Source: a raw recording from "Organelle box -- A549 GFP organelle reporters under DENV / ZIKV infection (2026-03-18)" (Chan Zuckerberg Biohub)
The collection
Live A549 human lung adenocarcinoma cells, each well carrying one GFP-tagged organelle marker, were imaged in 3D every 6 h on a spinning-disk confocal in two uninfected wells, a Dengue virus well and a Zika virus well. It is a multi-organelle imaging set; nobody chose this field for what it shows, and it may be uneventful.

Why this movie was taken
It is one of nine fields with this marker from the Zika virus well (D2). Left panel: GFP-tagged TOMM70, marking the mitochondrial outer membrane, as a maximum projection that may not span the cells' whole depth (gamma 0.7, fixed contrast; the brightest parts can saturate). Right panel: label-free phase of the same field, one plane, reconstructed from brightfield. Four frames, at 0, 6, 12 and 18 h after the first; 0.353 µm per pixel. Filming began a few hours after virus was added; exact delay and dose are not given. No channel reports which cells are infected. Cells can move, divide or detach unseen between frames. Bleaching, drift and focus are uncorrected. Fields of one well may overlap and are not independent replicates.

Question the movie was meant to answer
Do the mitochondrial marker's distribution and brightness, or the cells' number and shape, change over 18 h in a well given Zika virus, and if so, how does this compare with uninfected and Dengue wells?

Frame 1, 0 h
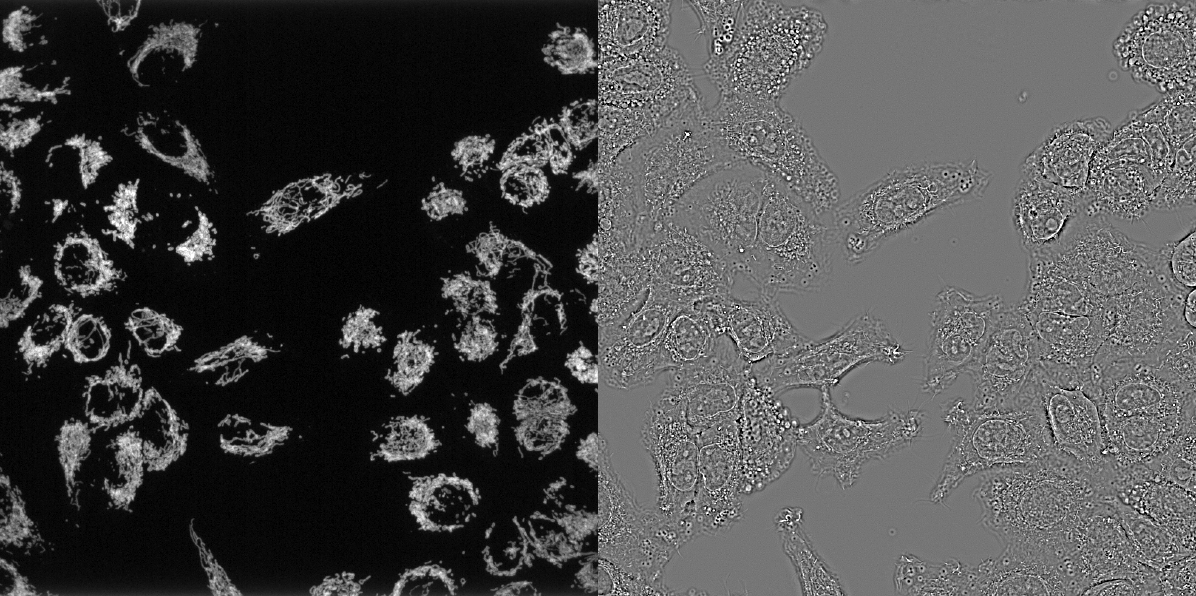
These A549 lung epithelial cells carry GFP on TOMM70, an outer-membrane receptor that helps hand newly made proteins to the TOM import channel, so the marker traces the mitochondria. The mitochondria normally fuse, divide and travel along microtubules, and their shape shifts with metabolism and stress. Zika virus replicates on remodelled ER, which contacts mitochondria. In other work TOMM70 also supports antiviral signalling through MAVS [PMC7583919], and flaviviruses have been reported to elongate or fragment mitochondria depending on virus and cell type [PMC7381349]. The experiment asks whether either change, or cell loss, develops here.

Most cells are attached and well spread in islands around open substrate, covering about 70% of the field, with nuclei and nucleoli visible in phase. Their mitochondria gather around the nucleus, leaving much of the thin periphery empty. Shape varies between neighbours: the elongated cell in the gap holds long tubules aligned with its axis, others hold dense clusters of short tubules, and two touching cells near the gap carry bright crescents on the outer sides of their nuclei, with detached pieces. One cell beside the gap is packed with round vesicles or droplets of unknown origin, and cells at other island edges are similarly loaded. With virus added only hours ago and no infection reporter, none of this can be assigned to Zika. This is the baseline.

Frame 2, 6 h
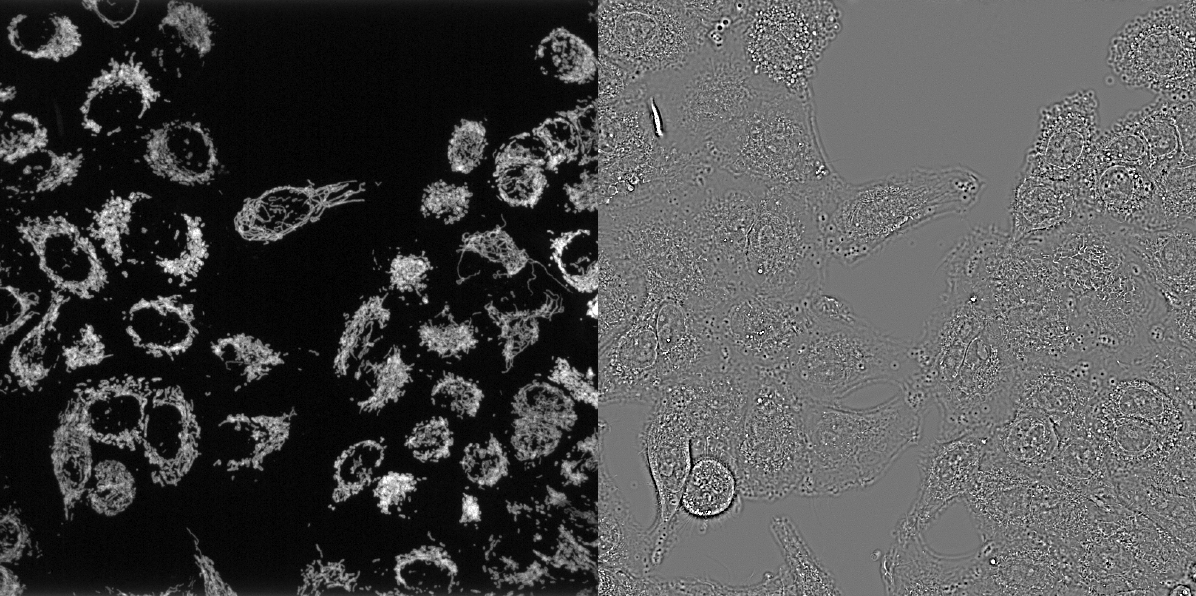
The culture is still growing and spreading, with no sign of widespread cell loss. Two stretched cells at the near island's edge have flattened into broad fans, and their thin lamellae now touch the far island across the middle of the gap, so the cells' first bridge is made; cover rises from about 70% to 79%. The far island holds more separate mitochondrial clusters, through division, migration or both. The vesicle-packed cell has stayed in place and flattened, its mitochondrial ring intact while its vesicles have thinned and scattered. One cell has rounded up at the near island's free edge, with TOMM70 spread through its body. That fits mitosis, when cells round and mitochondria disperse, but with no chromosome marker, early detachment or death is also possible.

Mitochondrial shape is still set cell by cell. The elongated cell in the gap keeps long tubules, now bundled into its protrusion, probably along microtubules. The bright crescents in the touching pair have lengthened around their nuclei and remain made of short pieces, and several neighbours carry similar rods. TOMM70 brightness within mitochondria is unchanged. This mixture gives no clear Zika signature; uninfected wells would need the same comparison.

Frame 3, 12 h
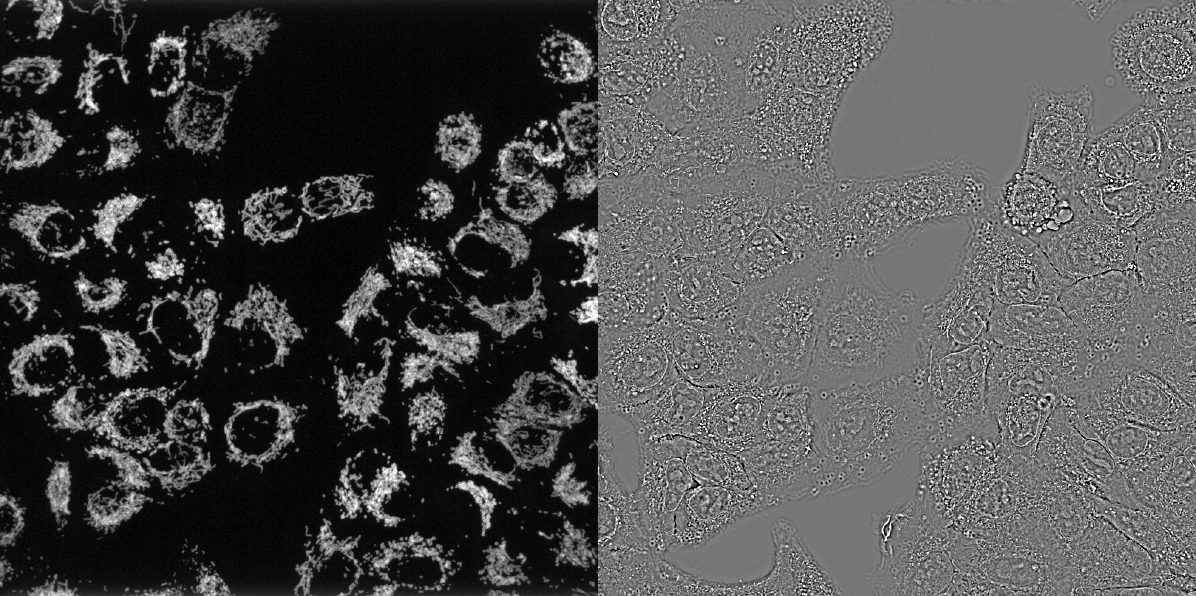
The culture is still proliferating and closing: the first contact between the islands has widened into a broad bridge, cover reaches about 85%, and only smaller openings remain. The rounded cell at the near island's edge is gone, and spread neighbours with perinuclear mitochondrial rings occupy that area. This favours completed mitosis, though detachment between frames remains possible. Where the elongated cell stood, two adjacent cells now hold separate mitochondrial networks. They may be its daughters or the cell plus an incoming neighbour. Their tubules are shorter and less bundled than its long array, as expected when mitochondria fragment for division and then refuse, or when a protrusion is remodelled.

At the far island's edge, one cell has contracted and blebbed around a small mitochondrial cluster, yet its nucleus is still outlined; this could be reversible stress or early death. Deeper in the same island, neighbouring cells are packed with vesicles and their mitochondria are short, separate pieces. Short, chunky clusters also persist in the near island beside tubular rings. TOMM70 brightness varies by cell without a field-wide shift, but detached mitochondrial pieces have become more frequent. More fission, or spreading that separates mitochondria, could do this, and neither points to Zika alone.

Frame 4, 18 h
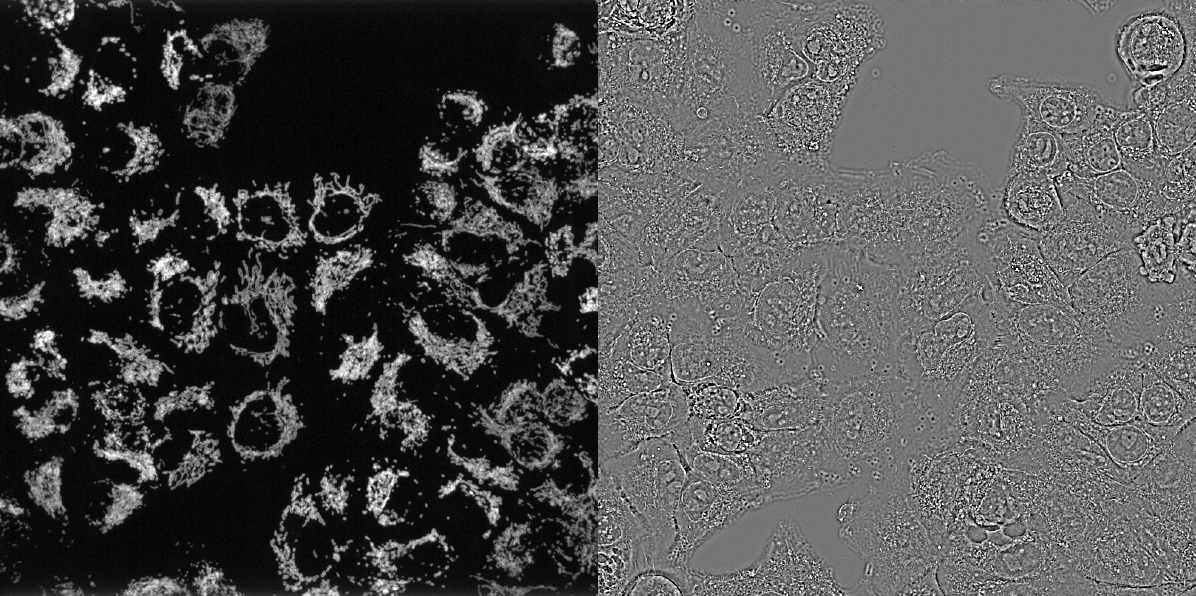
The culture has sealed across its middle: the islands' lamellae have merged, closing the small opening there, and cells cover about 89% of the field. The two adjacent cells in the former gap have flattened, their mitochondria now rings around the nuclei. Another bridging cell has extended its compact network into long tubules, so fusion and transport continue there.

Elsewhere more cells look stressed. In the near island, two neighbours have become contracted and granular in phase, and TOMM70 there has gone from rings to scattered short pieces. Stress-induced fission could do this, but so could a recent division. At the far island, a vesicle-rich cell that had been spread has rounded with its mitochondria gathered to one side, and a lobed, contracted pair may be dying or dividing. The vesicle-packed cells deeper in this island still hold short mitochondria, and clear bodies several micrometres wide, perhaps vacuoles or blebs, now lie beside one nucleus. The blebbed cell's site holds a compact cell with a visible nucleus, so that cell probably recovered.

TOMM70 brightness is unchanged, but short, detached mitochondria are commoner than at the start. In other work Zika fragments mitochondria [PMC7381349] and swells ER into vacuoles [PMC6971992]; only infection labelling could tie these cells to virus.

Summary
A549 cells keep their mitochondria around the nucleus while fusion, fission and microtubule transport reshape them; TOMM70 marks the outer membrane. At 0 h two islands flanked open substrate, and each cell had its own pattern: tubules, rings, crescents or dense short clusters. By 6 h both islands had spread thin, mitochondria-poor lamellae that first touched across the gap, and one cell had rounded with TOMM70 throughout its body. By 12 h spread cells occupied its place, favouring mitosis. Two networks then stood where one elongated cell had been, and the bridge between islands had widened.

By 18 h the middle had sealed, leaving openings at either end. Those two networks had become rings, and a bridging cell had extended long tubules. Scattered cells elsewhere were rounded, contracted, vesicle-packed or possibly vacuolated, some with mitochondria in short pieces. The cell that blebbed at 12 h probably recovered. The culture mainly grew and spread, while short, detached mitochondria became commoner.

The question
The movie answers this partly. TOMM70 brightness within mitochondria stays flat (within about 3%), while the area they fill grows as cell cover rises from about 70% to 89%. Cell number appears to rise too, by division, immigration or both, without widespread loss. Detached mitochondrial pieces roughly double relative to mitochondrial area by 18 h, though tubular cells persist. Growth and steady or slightly falling brightness also occur in three uninfected fields and one Dengue field. Detached pieces rose less there, about 1.1- to 1.5-fold in uninfected fields and not at all in the Dengue field, while a second Zika field rose 1.6-fold. About 35 to 40% of small pieces are round in the two Zika fields at 18 h, against 17 to 24% in the others, but this field already had as many at 0 h. This leans toward mild fragmentation in the Zika well. It does not show the virus caused it: infected cells are unmarked, each infection has one well, and density or focus may contribute. In other work Zika-infected A549 cultures began rounding at around 24 h after infection [PMC9431523], so filming may end near the onset of visible damage.

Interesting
1. Mitochondria in both Zika fields examined end with more short, detached pieces than those in the uninfected and Dengue fields. Zika fragments mitochondria in retinal epithelial cells by 48 h [PMC7381349], yet elongation is reported in liver cells; my confidence in a virus effect is low to moderate. One-sided crescents are no clue, since uninfected cells have them too. Scoring mitochondrial length in cells stained for viral NS3 or dsRNA, across several wells, would test this.

2. The elongated cell's site passes from one bundled array (6 h) to two networks (12 h) and two similar rings (18 h). Sister cells may inherit similar mitochondria and remodel in parallel; I am moderately confident of division, less of inheritance. Imaging every 10 minutes with a chromatin marker would show both.

3. The vesicle-packed cell beside the gap at 0 h stays put, but by 6 h it has flattened and its vesicles have thinned. It may have consumed lipid droplets, cleared vacuoles or simply spread them apart; confidence is low. Faster imaging with lipid-droplet and endosome dyes would distinguish these.

